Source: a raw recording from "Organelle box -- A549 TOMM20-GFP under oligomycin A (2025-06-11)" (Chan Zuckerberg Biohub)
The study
Live human A549 lung adenocarcinoma cells, endogenously GFP-tagged at TOMM20, are given oligomycin A (0.5 or 5 µM), which blocks mitochondrial ATP synthase, or the vehicle DMSO, and imaged in 3D on a spinning-disk confocal. Filming starts about 3 h or about 21 h after treatment. Each of the six conditions has one well with nine fields.

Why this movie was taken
It is one field of many in a collection recording an organelle marker across doses and treatment times; it was not chosen for what it shows. Cells are uninfected, in well 02, given 0.5 µM oligomycin A 21 h before the first frame. Top left: TOMM20-GFP (mitochondrial outer membrane). Top right: brightfield, one plane. Bottom left: nuclear stain. Bottom right: merge, GFP green and nuclei magenta. Scale 0.349 µm per pixel. Only 3 frames, at 21, 22 and 23 h after treatment, so cells can move, divide or detach unseen between them. GFP is a maximum projection that may not span the cells' whole depth. Fluorescence is shown at gamma 0.7 with fixed contrast, and the brightest parts can saturate. Bleaching, drift and focus are uncorrected. Fields of one well may overlap and are not independent replicates.

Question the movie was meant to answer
What do the mitochondria, nuclei and cells look like at this dose and time, and does anything change between frames?

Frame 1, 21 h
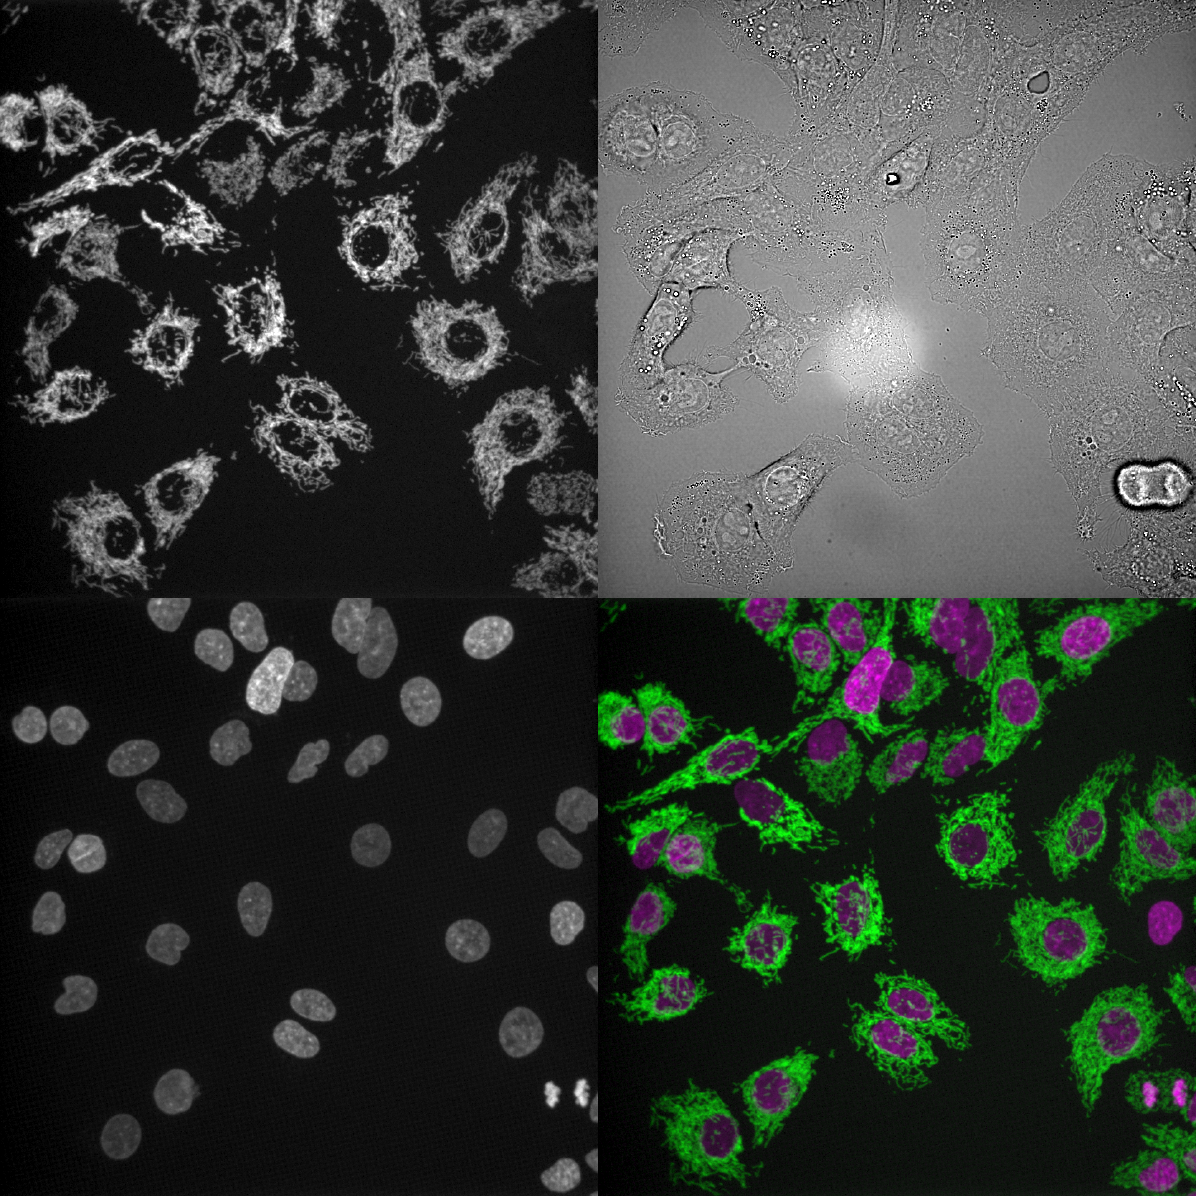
These A549 cells carry mitochondria as a dynamic network that fuses, divides and travels along microtubules. TOMM20, a receptor of the outer-membrane import complex, outlines that network but does not report ATP or membrane potential. Normally protons returning through ATP synthase drive ATP production. Oligomycin A blocks that return path, which in other work slows respiration, tends to hyperpolarize the inner membrane and leaves cells dependent on glycolysis; in other cultured human cells it also drives OMA1-dependent cleavage of the fusion protein OPA1 within about 4 h [PMC10981713], which would favour fragmentation.

After 21 h at 0.5 µM, most cells remain spread, with smooth interphase nuclei, a few of them indented. Their mitochondria are still largely threads and branched tubules, with some short pieces, so wholesale fragmentation has not occurred. The network crowds around the nucleus, with thin cytoplasm extending well beyond it. Vehicle-treated cells at this hour have the same arrangement and a similar mix of threads and short pieces, so neither needs oligomycin to explain it. TOMM20 varies between cells. One nucleus near the right edge has almost no signal around it; the cell is spread at the same level as its neighbours, so it probably lacks the tag.

Division continues too: near the lower right, a cell in late anaphase or telophase has two separated, condensed chromosome sets and a pinched waist, with dimmer mitochondria spread through its rounded body. Glycolysis probably supplies enough ATP for this, as it can in other tumour cells with blocked ATP synthase [PMC6255871].

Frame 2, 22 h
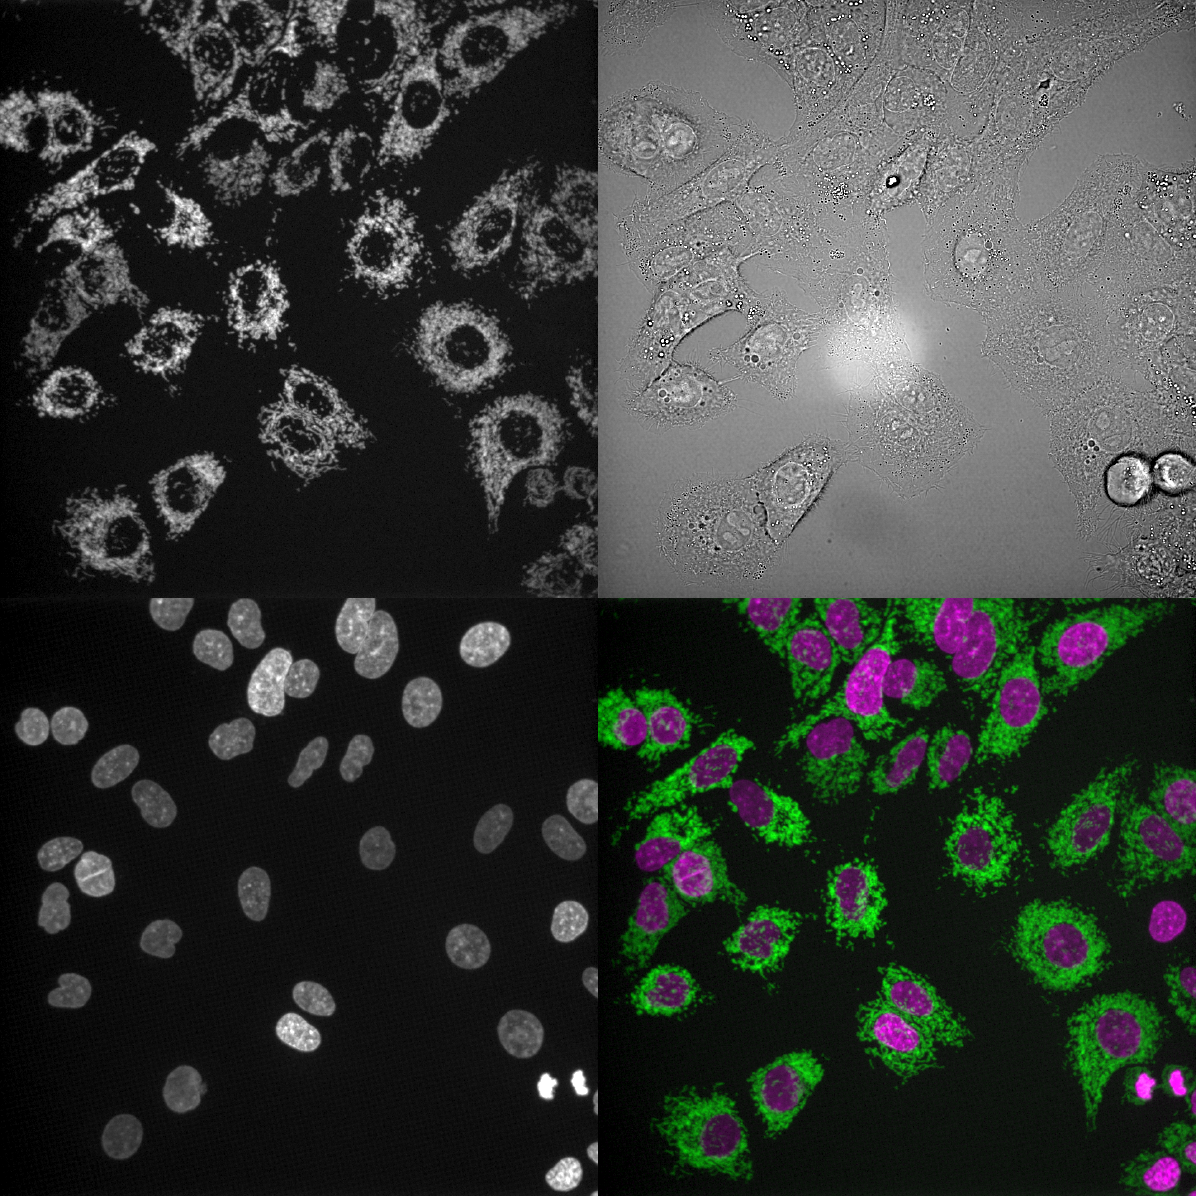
Mitochondria in nearly every cell have shifted toward division over this hour: the threads and branched tubules have become short rods and dots, still gathered around the nucleus. The lower central pair keeps some of its longer tubules. Individual fragments are resolved and nuclear texture stays crisp, so defocus alone is unlikely to explain this.

Such a change usually means that DRP1-driven fission is outpacing fusion, for example after OPA1 cleavage. Because the cells changed together, 21 h into treatment, a shared acute stress is plausible. Vehicle cells filmed the same way keep more long tubules over this hour but lose some, so filming or culture stress probably contributes; oligomycin may make cells more sensitive to it.

Most cells stay spread with intact nuclei, but the first are faltering. A cell below the dividing pair has pulled back its edge, leaving retraction fibres, and its nucleus has brightened. One nucleus of the central pair is about 1.8 times brighter at unchanged size, so it has probably taken up or kept more dye.

The dividing cell has furrowed into two rounded daughters, still joined by a thin bridge containing mitochondria. Their chromatin remains compact and brightly stained. An hour after segregation this suggests delayed mitotic exit, perhaps from low ATP or light damage.

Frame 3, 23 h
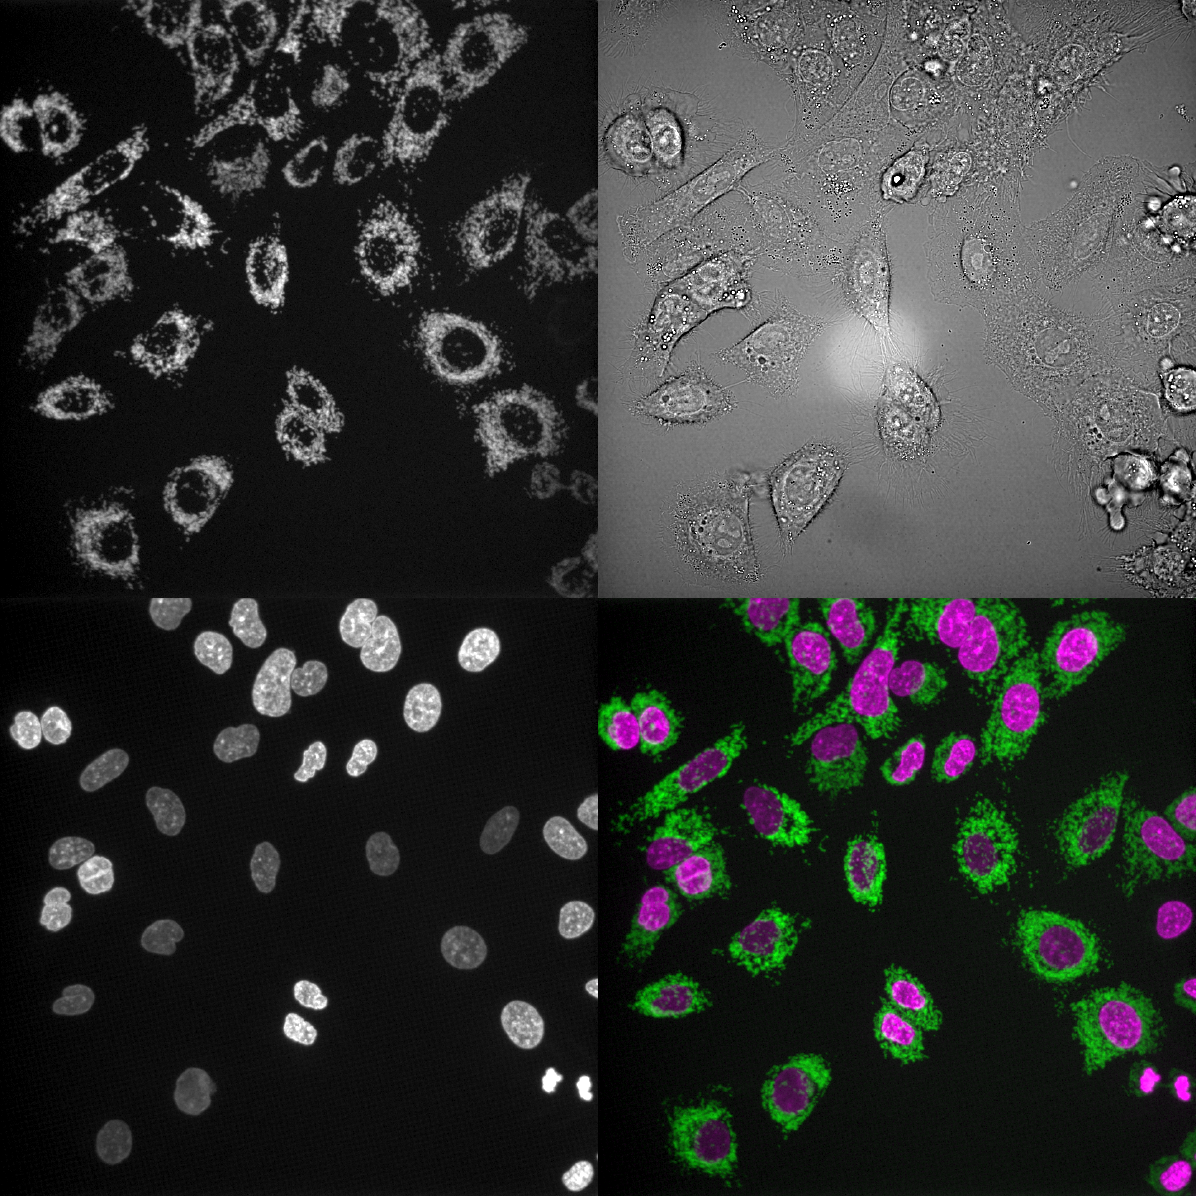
Stress has now spread from the mitochondria to whole cells: many are pulling in their edges, and a few look to be dying. The lower central pair, which had kept longer tubules, now has short pieces and has drawn in its broad lamella, leaving thin retraction fibres still attached to the substrate. Cells at the upper right are also fringed by fibres. Actomyosin contraction with weakening adhesion would produce this.

Nuclei in the central pair have lost more than a third of their area since 22 h and brightened, and those of two small cells above have also shrunk and brightened, suggesting chromatin compaction. Others brightened at nearly unchanged size, so more dye may be accumulating, perhaps through leakier membranes or weaker ATP-driven efflux. About half the nuclei are now at least 1.5 times brighter than at 21 h, while roughly a fifth have barely changed, so neighbours in one field differ in how far they have declined.

At the right edge, cells have rounded and blebbed, including the two daughters. Their chromatin is still compact two hours after segregation, and the bridge between them persists, which fits failing cells better than a brief mitotic delay. Apoptosis is plausible, but TOMM20 cannot show cytochrome c release.

Oligomycin is not required for this decline: vehicle cells filmed from 3 h also bleb and brighten. In two vehicle fields at 23 h, though, cells retract without such widespread blebbing, and fewer nuclei brighten, so oligomycin may hasten a decline that filming or culture stress can cause alone.

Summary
Mitochondria balance fusion against fission, and TOMM20 shows their shape but not their ATP output or membrane potential. Oligomycin blocks ATP synthase, so these cells probably rely largely on glycolysis.

At 21 h most cells were spread, with threadlike, branched mitochondria around smooth nuclei, and one cell was separating its chromosomes. At 22 h the network in nearly every cell had become short rods and dots, consistent with fission outpacing fusion. Most cells stayed spread, but one near the dividing pair had begun to retract and a few nuclei had brightened. The dividing cell had furrowed, but its daughters stayed joined by a thin bridge and kept compact chromatin. At 23 h mitochondria remained fragmented, and many cells had retracted, some leaving fibres attached to the substrate. About half the nuclei had brightened at least 1.5-fold since 21 h, several had also shrunk, and cells at the right edge, including both daughters, had rounded and blebbed.

Mitochondrial fragmentation thus preceded most retraction, which fits mounting stress but does not show that one caused the other. Vehicle cells filmed the same way also shortened their mitochondria and partly retracted, so light or culture stress probably drives part of the change.

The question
At 21 h, cells tolerate 0.5 µM oligomycin with mainly tubular mitochondria, intact interphase nuclei and a division in progress, and vehicle cells at that hour look similar. Things do change: mitochondria fragment between 21 and 22 h, and cell retraction, nuclear compaction and blebbing become prominent between 22 and 23 h. The 21 h frame best represents the treated state, since later frames may include damage from imaging.

The comparison with vehicle argues against assigning the decline to oligomycin alone. In two vehicle fields filmed over the same hours, mitochondria shortened more slowly, 1 of 22 and 6 of 16 tracked nuclei brightened at least 1.5-fold, against 14 of 28 here, and widespread blebbing was absent. A vehicle field filmed from 3 h, however, fragmented, brightened (12 of 28) and blebbed without any oligomycin. Oligomycin may therefore sensitize cells to filming or culture stress, but each condition is one well, and cell density and well differences remain alternatives. Hourly frames cannot give rates, and death was not measured directly.

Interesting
1. Nuclear staining may rise before visible collapse. In the lower central pair, one nucleus became about 1.8 times brighter by 22 h at unchanged size, while the cell was spread and kept longer tubules, then shrank by 23 h. Dye entry or retention may be an early stress sign, and more dye could itself worsen light damage. Confidence is moderate for the order, low for the mechanism. Test with frequent imaging, unstained and unilluminated wells, a dye-efflux inhibitor, a membrane-impermeant dye and a tagged histone.

2. Adjacent, similar-looking cells declined together: the lower central pair and two small cells above both compacted their nuclei by 23 h. If they are sisters, they may share inherited metabolic state or cell-cycle stage; local conditions could also explain it. Neighbouring nuclei in a vehicle field brightened as a group too, so this clustering need not involve oligomycin. Confidence is low. Test by tracking lineages from before treatment.

3. The daughters' chromatin stayed compact over two hours and the bridge between them persisted, and then they blebbed, so cells exiting mitosis may be especially vulnerable. Stain too bright for the display hides any fine loosening. Confidence is high for the sequence, low for generality, as this is one division. Test by comparing many divisions with and without oligomycin at several light doses, with cyclin B and caspase reporters.

